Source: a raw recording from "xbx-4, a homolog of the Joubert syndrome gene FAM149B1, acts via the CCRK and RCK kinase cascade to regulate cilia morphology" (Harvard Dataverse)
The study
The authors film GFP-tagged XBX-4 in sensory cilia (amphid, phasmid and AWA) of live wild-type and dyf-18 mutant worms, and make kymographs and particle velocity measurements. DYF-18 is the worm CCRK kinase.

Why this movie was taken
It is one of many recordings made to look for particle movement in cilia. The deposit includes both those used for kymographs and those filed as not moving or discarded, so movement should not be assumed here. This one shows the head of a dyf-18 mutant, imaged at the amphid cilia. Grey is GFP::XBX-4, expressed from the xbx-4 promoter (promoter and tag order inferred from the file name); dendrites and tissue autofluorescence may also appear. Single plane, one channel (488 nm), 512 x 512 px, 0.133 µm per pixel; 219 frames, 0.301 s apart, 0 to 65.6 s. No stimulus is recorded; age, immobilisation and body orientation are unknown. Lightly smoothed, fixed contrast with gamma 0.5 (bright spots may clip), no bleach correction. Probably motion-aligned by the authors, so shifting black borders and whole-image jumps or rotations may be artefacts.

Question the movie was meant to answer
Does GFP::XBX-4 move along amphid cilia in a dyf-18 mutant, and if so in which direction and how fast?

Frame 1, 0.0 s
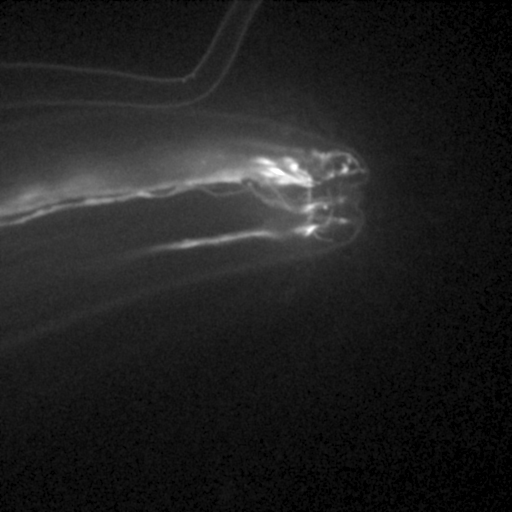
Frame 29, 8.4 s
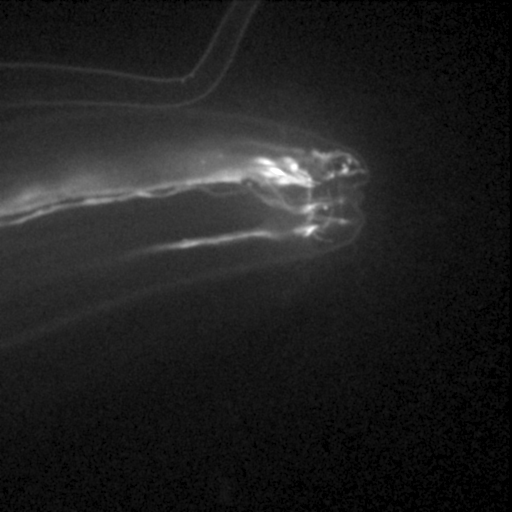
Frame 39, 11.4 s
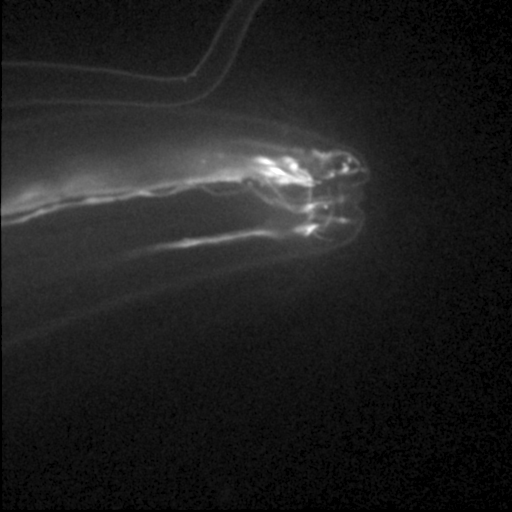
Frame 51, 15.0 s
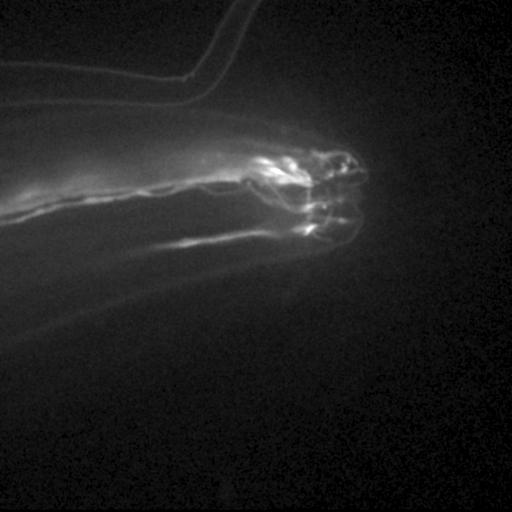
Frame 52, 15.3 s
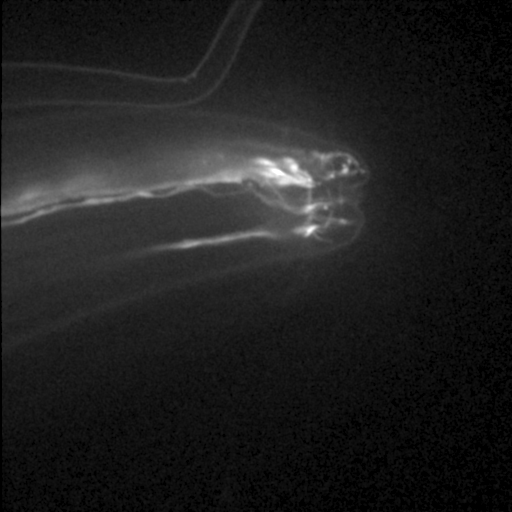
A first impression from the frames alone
The brightest XBX-4 streaks end about 7 µm behind the nose tip, so they may be dendrite endings rather than cilia. Seen: the streaks span roughly 8 µm, and their front ends lie about 7 µm behind the nose tip by the stated scale. Ahead of them only thin, dim or beaded processes and small spots are present. Established: wild-type amphid channel cilia are several micrometres long and run forward to a pore near the lip, so their bases are expected about this far behind the nose. Inference: either the streaks are distal dendrite endings or periciliary compartments, with the true cilia being the dim processes ahead, or the mutant's cilia lie too far back and miss the pore. The first reading means the notes searched for transport mostly in the wrong compartment and that XBX-4 drops sharply at the ciliary base. The second would be a ciliary position defect. This changes what the lack of visible transport means.

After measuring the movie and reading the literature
Bright streaks are probably bases plus inner cilia
The brightest glowing streaks in this mutant worm's nose reach further forward than the known positions of cilium bases and fade sharply before the tip, as they also do in two normal worms, so they more likely contain bases and the inner part of the cilia than nerve endings alone, although no marker proves it.

First, what is missing: no transition-zone or axoneme marker exists in this dataset, and an automated test of whether bright foci sit specifically at known base depths did not clearly beat an even spread (16 of 38 peaks within 8.3-13.6 µm, about 12 expected). Compartment names below are inferences.

The measurement is right. In this dyf-18 worm the bright GFP::XBX-4 streaks converge to a front end 7.3 µm behind the nose, and signal then falls from 0.46 to 0.06 in background-subtracted units. The front stays put through the recording. Clipping is slight, and sharp structures lie ahead in the same plane, so neither saturation nor focus alone explains the end.

The reader assumed that ciliary bases lie about 7 µm behind the nose. Electron microscopy of wild-type heads puts them at 9.3 to 12.6 µm (PMC3965213). The bundle reaches ahead of 9.3 µm in 6 of 6 movies by hand and in 5 of 6 by the automated 30% front, with 096 failing, and 4 of 6 at 50%. This favours streaks that include proximal cilium over dendrite endings alone. In 2 of 6 movies, both dyf-18, a bright swelling drops to a much dimmer tapering shaft, as a periciliary swelling with a cilium would; neither wild type shows this step. In the main movie, foci in the hand-chosen region lie at 9.3-13.3 µm, but across six movies only 11 of 21 hand-picked swellings lie in the published range.

A backward shift of cilia in dyf-18 is not supported: fronts overlap with wild type, and the deepest swelling is in a wild type (15.5 µm). Two wild types at different tilts cannot exclude a shift of a few micrometres.

The sharp front remains. It is seen in 6 of 6 movies, including both wild types, as a fall of at least about tenfold on hand-drawn paths. ADF and ADL rods are 8.3 and 10.2 µm long and dyf-18 loss is reported to lengthen cilia, so axonemes probably continue beyond it. XBX-4 may be sparse in distal segments, as CEP41 is (PMC8185565), or thinner distal segments may simply look dim.

Kymographs did not decide. No strong one-way stream appeared in streaks or thin processes, although injected 5% particles were recovered; one streak was weakly forward in all thirds. Wild type behaved alike. The claim that transport was sought in the wrong compartment is therefore neither proved nor refuted.

The source paper could not be opened and may show this localisation already.

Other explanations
1. Only dendrite endings or periciliary compartments, with all cilium ahead (reader's first reading), about 20%. For: dendrites are also bright; base position match is not specific; no base-to-shaft step in 4 of 6. Against: the bundle reaches ahead of the published bases in 6 of 6 by hand, and tapering shafts lead from swellings in 2 of 6. The premise that bases lie about 7 µm behind the nose conflicts with 9.3-12.6 µm in a check.
2. Cilia misplaced backward (reader's second reading), about 7%. For: some swellings in dyf-18 lie at 14.5-14.8 µm (096, 108). Against: wild-type 133 has one at 15.5 µm, and fronts overlap between genotypes. Two wild types with different tilt cannot exclude a shift of a few µm.
3. Truncated cilia in dyf-18, about 8%. For: sharp end. Against: dyf-18 loss is reported to lengthen cilia (PMC9391949); wild type has the same fall (2 of 2).
4. The front dims because thinner distal segments carry less signal or leave the plane; about 35% as a contributor. Against focus alone: sharp structures (0.60-0.73 µm wide) lie ahead in the main movie.
5. Display or clipping artefact, below 3%.

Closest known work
Nearest for the anatomy: PMC3965213 (opened): wild-type transition zones 9.3-12.6 µm from the nose, ADL rods 10.2 µm, ADF 8.3 µm. Same region; differs: no XBX-4, no dyf-18.
Nearest for the pattern: PMC8185565 (opened): the Joubert protein CEP41/CEPH-41 is in transition zone and middle segment but not the distal segment, shown with co-localisation. Differs: another protein. Left as new: only the possibility that XBX-4 behaves alike, unproved here.
PMC13732483 (opened): measures cilium base-to-nose distance by light microscopy, ADL and ADF bases about 4 µm apart; bases shift distally in arl-13, bbs-7 and bug-1. Differs: no dyf-18 or XBX-4 in passages read.
PMC9391949 (opened): dyf-18 loss elongates cilia, including ADL middle segments (citing Park 2021). Differs: no XBX-4 imaging in passages read.
PMC8492061 (opened): swollen periciliary compartments with accumulated ciliary proteins in transport mutants. Differs: other proteins.
PMC13126320 (opened): xbx-4 mutant behaviour; no localisation found.
PMC8692433: could not be opened.

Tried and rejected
1. Automated match of peaks to published base positions: not better than an even spread by a clear margin (16 of 38 against about 12), so the depth match in the main movie is weak support only. The PCA body axis differed from the hand axis by up to 28° and was not used.
2. Kymographs as a compartment test, after registration. Main-movie asymmetry ran from -0.25 to +0.35 over six paths. Five were inconsistent in sign, or close to zero in at least one third of the movie; streak B was weakly forward in all three thirds (0.07, 0.25, 0.36). Injected particles of 5% local brightness at ±0.7 µm/s scored 0.41-0.79 in size, 10% particles 0.70-0.97. So no strong one-way stream; balanced or weak traffic would escape. Wild-type paths gave no strong consistent stream either (one was weakly forward, 0.03-0.08), so the test cannot tell cilium from dendrite.
3. The time-shuffled velocity score of a check was discarded: wobble inflates both directions.
4. Genotype comparison of fronts: tilt varies, two wild types only; hand axis fails for movie 135 (axial front -0.3 µm).
5. The thin beaded process ahead was not proved continuous with the streaks; it may belong to labial or cephalic cilia.
6. Very large fall ratios in a check (up to 121-fold) come from hand paths that run onto background; only 'at least about tenfold' is kept.

